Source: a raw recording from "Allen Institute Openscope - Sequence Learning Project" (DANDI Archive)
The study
Head-fixed mice on a running wheel passively watched three 2 s natural movie clips (A, B, C) while two-photon imaging covered four visual cortical areas at two depths each. Random-order sessions came before and after training sessions with the fixed order A-B-C. The collection was made to ask whether cortical neurons come to predict a learned sequence, and whether this is common to several areas.

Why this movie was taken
One excerpt of many, not chosen for its content. Awake female mouse 686385, 167 days old, Cux2-CreERT2;Camk2a-tTA;Ai93(TITL-GCaMP6f), three earlier training sessions on record; repeats 164-174 of 500, 16 min into the session. Lateromedial visual cortex (LM), 180 µm deep. GCaMP6f in upper-layer excitatory neurons brightens when a cell fires. Left: fluorescence, fixed contrast. Right: same field as dF/F against each pixel's median in this clip, black 0% to white +51%; activity lasting most of the clip would be hidden. Flickering speckle is noise. 142 frames over 59.26 s, about 0.42 s apart, each averaging four raw frames; pixels 1.21 µm. Clips run back to back: A starts at 0.8 s and every 6 s after, B 2 s and C 4 s later. Recorded running is near 0 cm/s until 45 s, then averages 13-35 cm/s per 3 s. Motion-corrected by the authors, smoothed; bleaching uncorrected.

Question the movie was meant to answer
Which cells change brightness, when, and is there any relation to the clips, their order or running?

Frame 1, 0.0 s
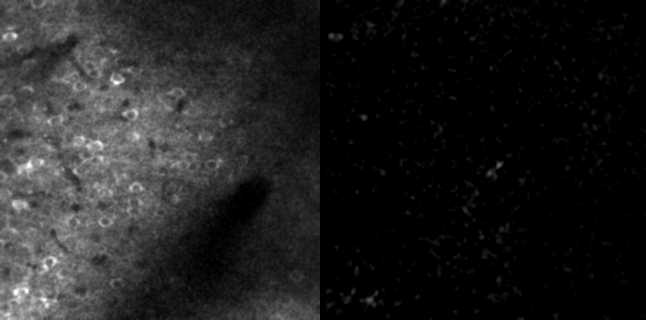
This is a patch of upper-layer excitatory neurons in LM, a higher visual area that receives input from primary visual cortex. When one of these neurons fires, calcium enters through voltage-gated channels and binds GCaMP6f. The indicator brightens quickly but dims over hundreds of milliseconds, so at 0.42 s per frame a burst appears as a glow rather than as separate spikes. Many somata appear as rings because the indicator fills the cytoplasm and is largely kept out of the nucleus, while the haze between them is neuropil, the mesh of dendrites and axons. Blood vessels lack the indicator and absorb light, and the broad dark wedge is probably the shadow of a larger surface vessel, so cells there and in the dim far side are poorly sampled.

The experiment asks whether cells favour particular clips, come to anticipate the fixed A-B-C order, or change with running. By the stated timing, the previous C is ending, A is 0.8 s away, and the mouse is nearly still. The population is mostly quiet against its own baseline: only a pair of spots near one edge, a small cluster near a corner and a patch beside the vessel shadow rise weakly above speckle. Bright rings at rest may reflect high expression or sustained calcium, not current firing. One frame cannot link any of this to C or to expectation of A.

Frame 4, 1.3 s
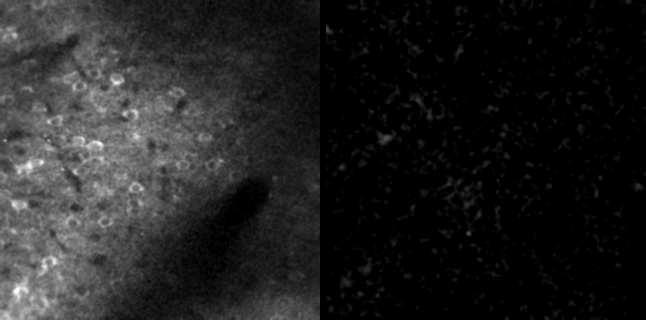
The LM population stays mostly quiet as the previous C gives way to A, so this first transition brings no strong, widespread response. The weak glows at the start, including the paired spots near the edge and the patch beside the vessel shadow, have largely gone by 0.4 s. That is fast enough for the tail of a small GCaMP6f transient as calcium is cleared, but they were too faint to confirm as firing.

About half a second into A, a small patch near a group of ring-shaped somata brightens slightly, and a loose haze rises over the well-lit tissue. Diffuse signal like this could be neuropil, where many axons and dendrites respond weakly to the new input from primary visual cortex. However, it appears in only one frame and barely exceeds the flicker, and some rings change shape as if the brain moved slightly in depth. Whether it follows A onset needs the later repeats.

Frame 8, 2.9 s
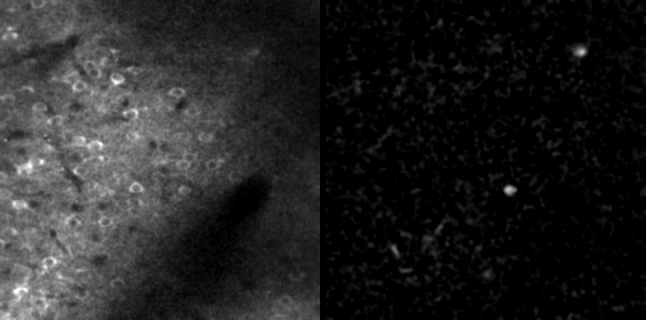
Two LM neurons fire late in clip A while most of their neighbours stay quiet, the sparse activity expected of upper-layer excitatory cells. Both somata begin to brighten at 2.1 s, 1.3 s into A, and peak at 2.5 s. The one nearer the vessel shadow exceeds +51%, while its neighbour rises less. Their lag after A onset argues against an onset response; they could be driven by a later scene in A, by shared input, or by spontaneous firing.

By 2.9 s the weaker cell is back near baseline and the stronger is fading, as GCaMP6f releases calcium and the cell pumps it out. A third neuron on the poorly lit side has just brightened around the change to B, too close to tell late A from B. The weak patch noted at 1.3 s became a ring at 1.7 s and then faded, so it was probably a small somatic transient. A branched, dendrite-like glow at 1.7 s lasted a single frame and remains unconfirmed.

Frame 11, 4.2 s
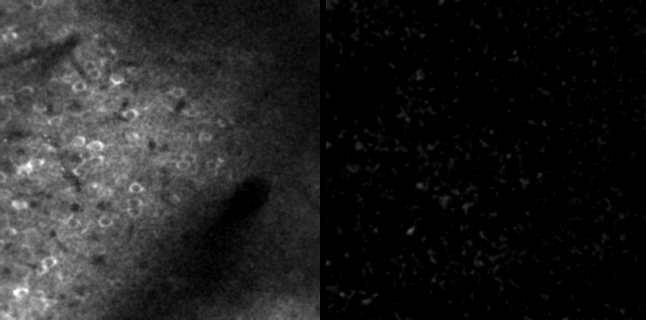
One LM neuron among the well-lit somata fires strongly about 1 s into clip B while most of its neighbours stay quiet. It begins to brighten at 3.4 s, 0.6 s into B, and reaches about +50% at 3.8 s, with faint processes beside the soma that may be its own dendrites. A second, ring-shaped soma about 50 µm away brightens weakly at 3.4 s only, so the two may have shared a brief input. The mouse is nearly still, so running does not explain them; a scene in B or spontaneous firing could.

By 4.2 s the strong cell is down to about +6%. The late-A neuron follows a similar course, from about +95% at 2.5 s to +29% and then +2% in successive frames. Such falls are what GCaMP6f would give after a short burst, as calcium is pumped out and the indicator lets it go, so these cells probably stopped firing soon after their peaks. The second soma's ring looks fainter at 3.8 s than before or after, which allows a slight shift in depth, but the resting cells as a whole keep their usual outlines. The cell on the dim side is also dark by 3.4 s.

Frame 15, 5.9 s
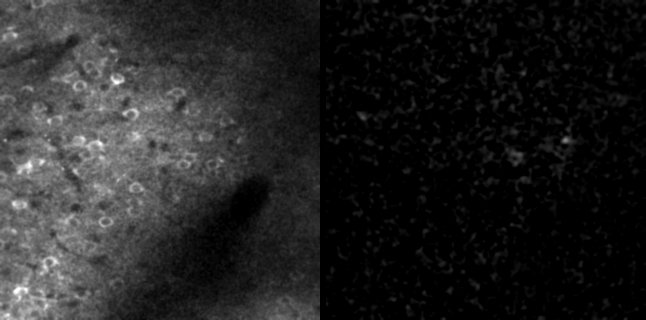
Several LM neurons fire together around the start of clip C, the first co-active group in this excerpt. The field is near baseline at 4.6 s; C begins at 4.8 s, and by 5.0 s four separated somata brighten strongly, the brightest with a thin process, probably its own dendrite. A few others and the neuropil haze rise weakly. This fits a shared visual drive at C onset, whereas the A and B onsets brought nothing comparable. One repeat cannot exclude a spontaneous joint event or an effect of expected order, but near-zero running makes locomotion an unlikely cause.

The cells then diverge. The brightest soma is near baseline by 5.5 s although its ring remains visible, so a brief burst with fast decay fits better here than a depth shift. The cell beyond the tip of the vessel shadow stays bright, while another on the well-lit side strengthens, suggesting longer or later firing. By 5.9 s only faint traces remain, although C is still playing.

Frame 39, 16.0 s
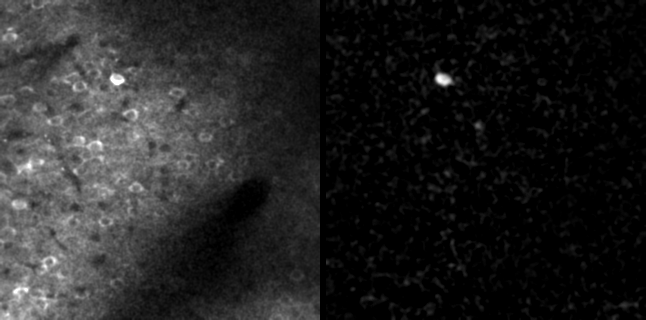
Clip C again recruits several LM neurons, and they are largely the cells that fired in the first repeat. At 10.9 s, around C onset, the cell beyond the tip of the vessel shadow and a well-lit soma are bright, and the soma that was brightest at 5.0 s returns weakly. By 11.3 s the vessel-tip cell reaches about +90%, while a second well-lit soma and a dim-side cell, both active at 5.5 s, join it and the first soma fades. The repeated membership favours drive by C's opening scene, and none of these cells rises clearly in late B. The vessel-tip cell is now a good candidate for a C preference.

Clip A drives single cells. A soma about 12 µm from the candidate fires at 7.6 to 8.0 s and again at 13.9 s, each time about 1 s into A. A ring-shaped soma fires strongly at 13.4 s, 0.6 s into A, where a weak patch appeared at 1.3 s.

In B, a cell in dimmer tissue fires at 15.1 s, just after onset, with thin processes. An already bright ring-shaped soma then fills in at 15.6 s and is still strong at 16.0 s; it is not the cell that fired in the first B. Near-zero running makes locomotion an unlikely driver.

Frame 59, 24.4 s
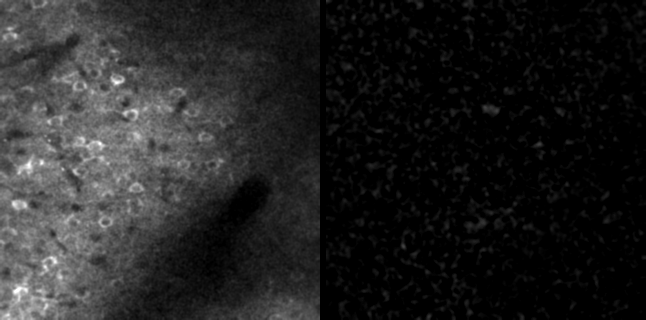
LM repeats its early-C group in two successive cycles, and a small co-active group fires in the B between them. At 16.8 to 17.2 s, and again at 23.1 to 23.5 s, the same members light up: a well-lit soma first, then the C candidate beyond the tip of the vessel shadow, which exceeds +100%, with the second well-lit soma and the dim-side cell. The candidate stays bright for about three frames each time and is at baseline by 24.4 s, a similar duration to earlier repeats. The field is quiet at 18.5 s, late in C, so this firing is confined to the clip's opening. Four C presentations in a row now favour shared visual drive.

About 0.6 s into B, at 21.4 s, the soma that fired in the first B fires again and stays bright at 21.9 s. Its weak companion from 3.4 s brightens too, as does the neuron that fired late in the first A. Co-activity is therefore not special to C, and this pair may prefer the same scene in B, although it was silent in the intervening B. The ring-shaped cell active at 16.0 s is silent throughout this B.

Another dim-side cell glows at 22.7 s, too close to C onset to call anticipation. The mouse remains nearly still.

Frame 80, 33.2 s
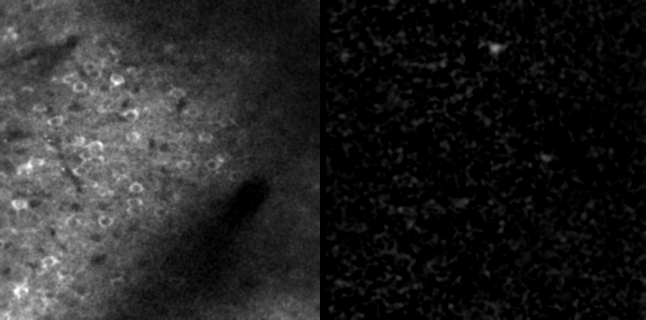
LM again fires its small group early in clip C. The field is quiet at 28.6 s, 0.2 s before C. At 29.0 s the C candidate beyond the tip of the vessel shadow and one well-lit soma are bright; by 29.4 s the candidate exceeds +100%, the second well-lit soma has joined it and the dim-side cell rises more weakly. The same four cells have now fired in all five C presentations, starting within about half a second of onset. This favours drive by C's opening scene, and the quiet beforehand gives no sign of anticipation. By 30.3 s they are near baseline, consistent with short bursts.

In A, a different soma begins to brighten at 31.5 s and fires strongly at 31.9 s with short processes, probably its proximal dendrites, then is dark by 32.4 s. The candidate's immediate neighbour glows weakly at 31.9 s, 1.1 s into A, in the same place and at the same phase as in earlier A clips. It is a separate cell, about 12 µm from the candidate's centre.

In B, a well-lit soma fires strongly at 27.7 s, 0.9 s after onset, but the previous B group does not return. At 33.2 s, 0.4 s into the next B, only weak patches appear. Running is still near zero.

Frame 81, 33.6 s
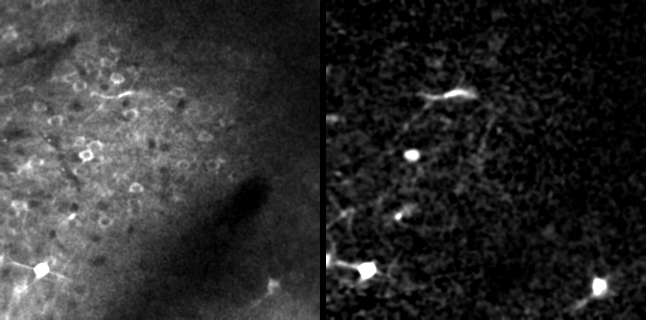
A scattered group of LM neurons fires together 0.8 s into B, after only weak patches 0.4 s earlier. Two somata with proximal dendrites, one of them across the vessel shadow, exceed +51%, as does a ring-shaped soma among the well-lit cells. A long, branched process also lights up. It is probably a dendrite carrying calcium raised by its own cell's spikes or local input, with its soma out of plane. A compact spot may be another dendrite cut in cross-section.

The short delay fits drive by B's opening scene, although spontaneous co-activity remains possible. One member, the well-lit soma with dendrites, also fired 0.9 s into the previous B, which supports visual drive for that cell. The ring-shaped soma is neither of the cells that fired strongly in earlier B clips, so the group as a whole is new. Near-zero running makes locomotion unlikely, and the previous frame came too early to judge this repeat.

Several resting outlines fade here, more than in any earlier frame, so a depth shift probably adds to the gains, especially in thin processes. It is less likely to explain such bright, widely separated somata.

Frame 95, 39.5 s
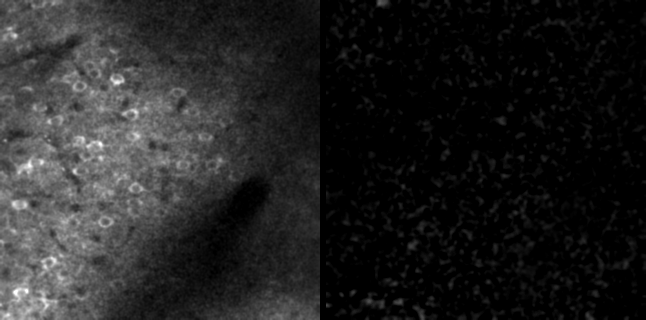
LM's B group breaks up cell by cell, and the early-C group then fires on schedule. The soma across the vessel shadow and the ring-shaped cell stay bright at 34.0 s and are near baseline by 34.5 s, along with the long dendrite. The well-lit soma with dendrites exceeds +50% for three frames and then fades into C, probably because it fired longer or in a larger burst.

At 34.9 s, just after C onset, one well-lit member of the C group brightens. At 35.3 s the C candidate beyond the tip of the vessel shadow exceeds +100% and the dim-side cell gives its strongest response so far, whereas the second well-lit soma is weak. By 35.7 s the candidate is already fading. A sixth successive response supports drive by C's opening scene, with each cell's strength varying separately.

In A, the ring-shaped soma that fired at 13.4 s fires strongly again at 37.4 s, 0.6 s after onset, and the candidate's immediate neighbour follows at 37.8 s. Both seem to prefer moments in A, though neither responds strongly every time. Another dim-side cell brightens at 38.7 s, late in A.

The field is quiet at 39.5 s, 0.7 s into B, so the strong B group is not returning at the same phase. Running remains near zero.

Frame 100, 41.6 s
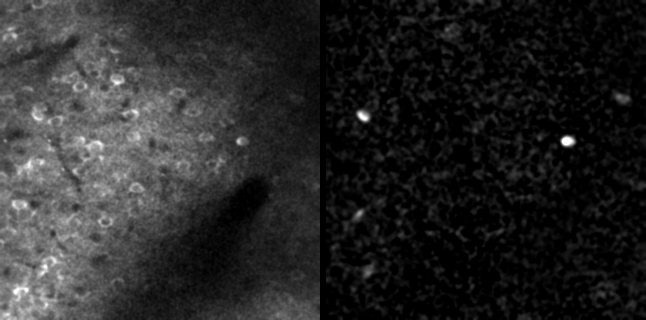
LM again fires its scattered group just after clip C begins. At 40.8 s, around C onset, only one well-lit member rises, and weakly. By 41.2 s the C candidate beyond the tip of the vessel shadow reaches about +130%, its strongest response so far, and the second well-lit soma and the dim-side cell join it as the neuropil haze rises. The same four cells have now fired in seven successive C presentations. This strengthens the case for shared visual drive by C's opening scene, and the absence of a clear rise in late B gives no sign of anticipatory firing.

The cells then diverge: by 41.6 s the candidate remains bright, the second well-lit soma strengthens and the dim-side cell fades. The first soma has already gone. A similar order appeared in earlier repeats, so it probably reflects different response delays to the same scene as well as different burst lengths.

The earlier B group does not return. B brings only one moderate soma and a weaker neighbour at 40.3 s, 1.5 s in, so the strong response at 33.6 s was variable or spontaneous. Running is still near zero.

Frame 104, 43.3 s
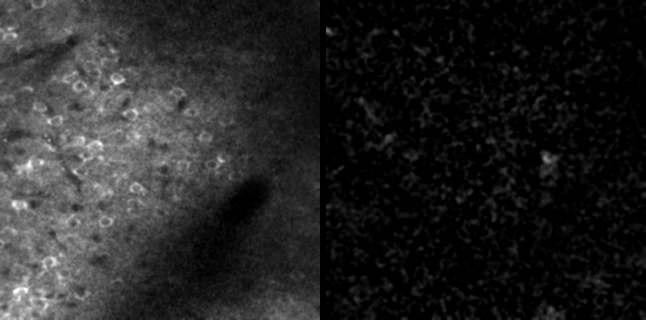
The LM group's burst in C ends by mid-clip, and the population returns to sparse, weak activity as A begins. The well-lit soma is near baseline by 42.0 s, and the C candidate is only faintly raised before disappearing by 42.4 s, while C is still playing. This supports brief firing tied to C's opening rather than activity sustained through the clip. The cells fade over one or two frames, much as after earlier C bursts, which fits calcium clearance and release from GCaMP6f once firing stops.

A onset, at 42.8 s, again brings no strong group response. A small elongated spot brightens at 42.9 s and is gone by 43.3 s; it is smaller than a soma and could be a dendrite, but one frame cannot settle this. At 43.3 s, 0.5 s into A, a weak patch appears about 33 µm from the C candidate. It matches a soma that was active around 37.0 s, near the start of the previous A, rather than the candidate's immediate neighbour, which has not yet fired in this A. Running is still near zero.

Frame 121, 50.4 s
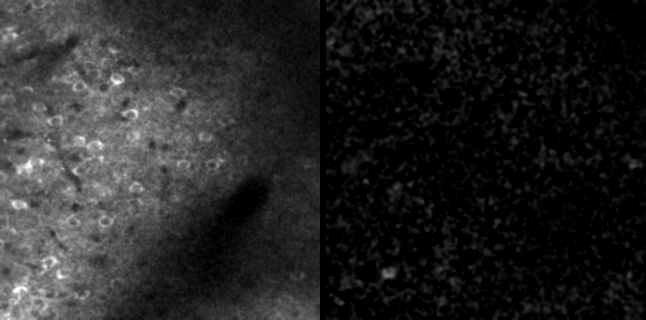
LM stays sparse after running begins at about 45 s, with no sustained population-wide rise. The haze lifts from about 45.4 to 48.3 s but is low again at 48.8 s while the mouse still runs. In primary visual cortex, locomotion increases pyramidal visual responses (PMC5030095), but here a depth shift or clip drive could explain the brief lift.

The early-C group responds again. At 47.1 s, 0.3 s into C, the C candidate reaches about +100% with its three usual partners, and the second well-lit soma peaks at 47.5 s. The response therefore persists during running without an obvious gain. One well-lit soma fires strongly at 46.2 to 46.7 s, about 1.5 s into B, where the same soma fired moderately at 40.3 s. Another is weakly active at 47.9 s and strong at 49.2 s, 0.4 s into A, alongside a second bright soma; running, A's content or chance could explain this.

The late-A dim-side cell seen at 38.7 s fires at 44.6 to 45.0 s, beginning before A ends and before the recorded running increase, and is faintly raised again at 50.4 s. That hints at a late-A preference. A well-lit cell glows at 44.6 and 50.4 s too, but its outline also appears at those times, so depth may contribute there.

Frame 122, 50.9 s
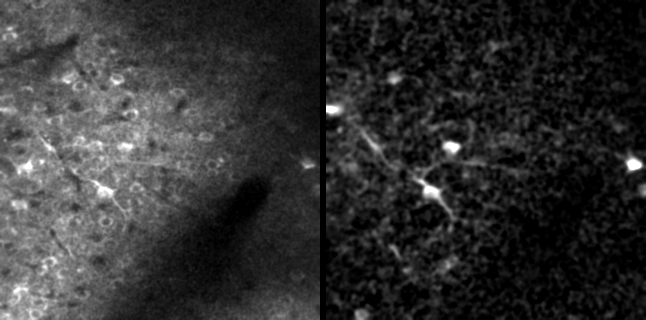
Several LM neurons light up together around the switch from A to B, but a depth shift probably accounts for part of this. One well-lit soma brightens along with branching processes that join it, so its dendrites seem to carry calcium too, probably from spikes spreading back into them. A compact soma nearby, one at the field's edge and the dim-side cell also exceed +51%; the dim-side cell is strongest, near +95%.

This frame is labelled about 0.1 s after B onset, but it averages about 0.4 s, so a fast visual response to B cannot be excluded. The dim-side cell was already faintly raised at 50.4 s, so its activity probably began in late A, as it did at 38.7 and 44.6 s. That could reflect A's final scene, anticipation or chance. Running is not required, because the first of those events came at rest.

The well-lit cell glowing at 50.4 s vanishes with its outline, while other resting rings change, as expected if running moved the brain. The similar picture at 33.6 s, also with changed outlines, may therefore owe more to depth than I allowed, weakening the case for a B-driven group. The bright cells differ between the two moments, apart from minor overlap, so this is not a return of that group.

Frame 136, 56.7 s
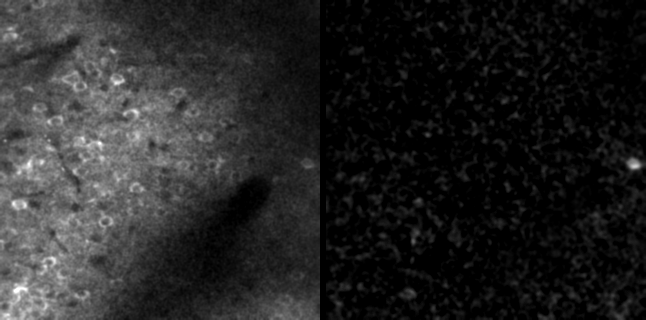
Individual LM neurons repeat their preferred moments here. The dendrite-bearing group fades by 51.7 s, 0.9 s into B, although at 51.3 s two other somata toward the dimmer edge fire at about +90 to +120%, one with a process, and one of them is still bright at 51.7 s. Changed outlines at the start of this burst mean depth may have added to it.

In C, a well-lit soma leads at 53.0 s, 0.2 s after onset, while the C candidate is only moderate. At 53.4 s the candidate exceeds +100% and the second well-lit soma is strong, with a weak dim-side response. The candidate fades by 53.8 s, when different cells glow. The order, one soma first and the others about one frame later, again suggests different delays to the same opening scene.

Two well-lit somata fire at 55.1 s, 0.3 s into A. At 55.9 s, 1.1 s into A, the soma right beside the candidate fires strongly, its largest response so far. This supports two adjacent cells with different preferences.

At 56.7 s the dim-side cell brightens near the A-to-B switch for the fourth cycle running. That recurrence makes chance less likely, but A's closing scene could explain it as well as anticipation of B, because the order never varies. Continued running brings no sustained rise across the population.

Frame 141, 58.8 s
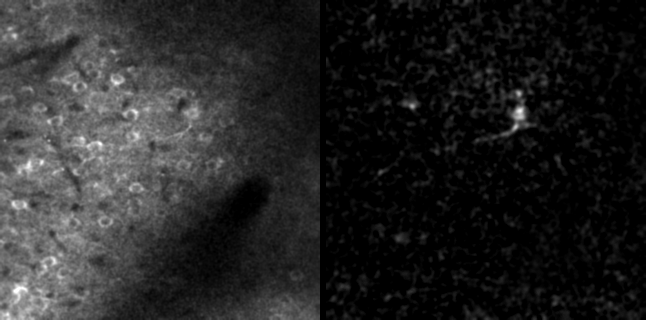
LM fires one cell at a time through clip B, and the dim-side neuron's burst at the A-to-B switch dies away gradually. That cell is still bright at 57.2 s, weaker at 57.6 s and dark by 58.0 s, a stepwise decline that fits continued or tapering firing followed by calcium clearance better than a sudden depth shift. No group fires at 57.6 s, 0.8 s into B, so the co-active group at 33.6 s still looks unreliable. A single well-lit soma fires at 58.0 s and is dark by 58.4 s.

At 58.8 s, around C onset, another soma brightens with a curved, branching process joined to it. Its soma was faintly visible beforehand, so it probably fired, with spikes carrying calcium into the proximal dendrites. The well-lit soma that usually leads the early-C group has also begun to brighten, with no rise in the preceding frames. Because each frame averages about 0.4 s, I cannot separate late-B firing, anticipation and a fast response to C in the branching cell. The C candidate is still dark, as expected from its usual slightly longer delay. Running continues without a sustained population-wide rise.

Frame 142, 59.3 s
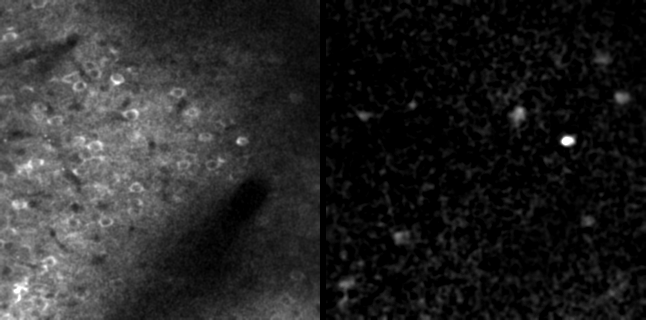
LM gives its early-C response once more. The C candidate near the tip of the vessel shadow goes from baseline to about +68% roughly 0.5 s into C. Its usual dim-side partner brightens at its usual strength, while the second well-lit soma is only weak and the leading soma is already fading. The candidate's silence at C onset gives no sign of anticipation and favours visual drive by C's opening scene. Because the response also occurred at rest, running is not required. The tenth successive response of these four cells makes this the most regular event in the excerpt, although their strengths vary separately.

The soma that lit up at 58.8 s is still moderately raised, but its branching process has vanished. Dendrites can clear calcium faster than somata, being thin, which would be enough to explain this. A few nearby rings also look sharper, so a small shift in depth may contribute, although the resting outlines across the field are no less stable than usual.

Overall, this excerpt supports sparse, variable firing with a recurring early-C group. Within this fixed order, a preference for C's content cannot be separated from an effect of the learned sequence.

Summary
Upper-layer excitatory neurons in LM pool visual input and fire sparsely; each burst admits calcium that brightens GCaMP6f, usually for about a second or less. Through ten cycles most cells stayed quiet, with brief events in single cells or small groups.

The clearest response is a group of four widely separated somata that fired early in all ten C clips: the cell beyond the tip of the vessel shadow, two well-lit somata and a dim-side cell. One well-lit soma brightened in the onset frame, the vessel-tip cell about 0.2 s later, and the other two close behind. All faded while C still played. The vessel-tip cell's immediate neighbour, about 12 µm away, fired instead about 1 s into A, clearly in six of ten repeats. A ring-shaped soma fired about 0.6 s into A in seven, strongly in two. Another dim-side cell was nearly silent for six cycles, then fired near the A-to-B switch in each of the last four.

A scattered group with bright dendrites appeared 0.8 s into B at 33.6 s and did not return. Running after 45 s brought no sustained population rise, although bright events were about twice as frequent as at rest.

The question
Largely answered for a few cells. Four are tied to early C and two more to moments in A. The C cells show no consistent rise before C, so they give no sign of anticipation. They responded at rest and during running; the vessel-tip cell peaked at about +75 to +129% at rest and +68 to +108% in three running repeats, so no gain is evident, though clipping of its brightest pixels limits this. Most other cells fired too irregularly, or with too much possible depth movement, to assign.

Fixed order alone cannot separate content from learned sequence. In a random-order recording of the same field nine days earlier, cells at positions matching the vessel-tip and dim-side C cells each fired clearly after four of seven C clips, preceded by A, B or C. The dim-side cell stayed near baseline in the other clips, while the vessel-tip cell also fired in one B and one A. If these are the same cells, C's content is enough to drive them. Elsewhere in mouse visual cortex, movie selectivity likewise largely survives scrambling of frame order and is present in still or running mice (PMC10619982).

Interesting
First, the four C cells respond with different delays, so a scene's onset may be carried by a short sequence of cells spread over hundreds of micrometres. I am fairly confident of the lead cell, less so of the rest at 0.42 s per frame. The unaveraged frames across all 500 repeats would test it.

Second, two adjacent somata prefer different moments, early C and mid-A. This fits the local diversity of tuning in mouse visual cortex, where clustering is only weak (PMC4974656). I am fairly confident, because a depth shift would not readily make neighbours alternate with the clips. Footprint-separated traces in shuffled clips would test it.

Third, the dim-side cell began to fire near the A-to-B switch only in the last four cycles, starting at rest. A's final scene, growing anticipation of B or a change in arousal could explain it. My confidence is moderate to low. Its response when A is followed by another clip, regressed on pupil size and a depth estimate, would decide.

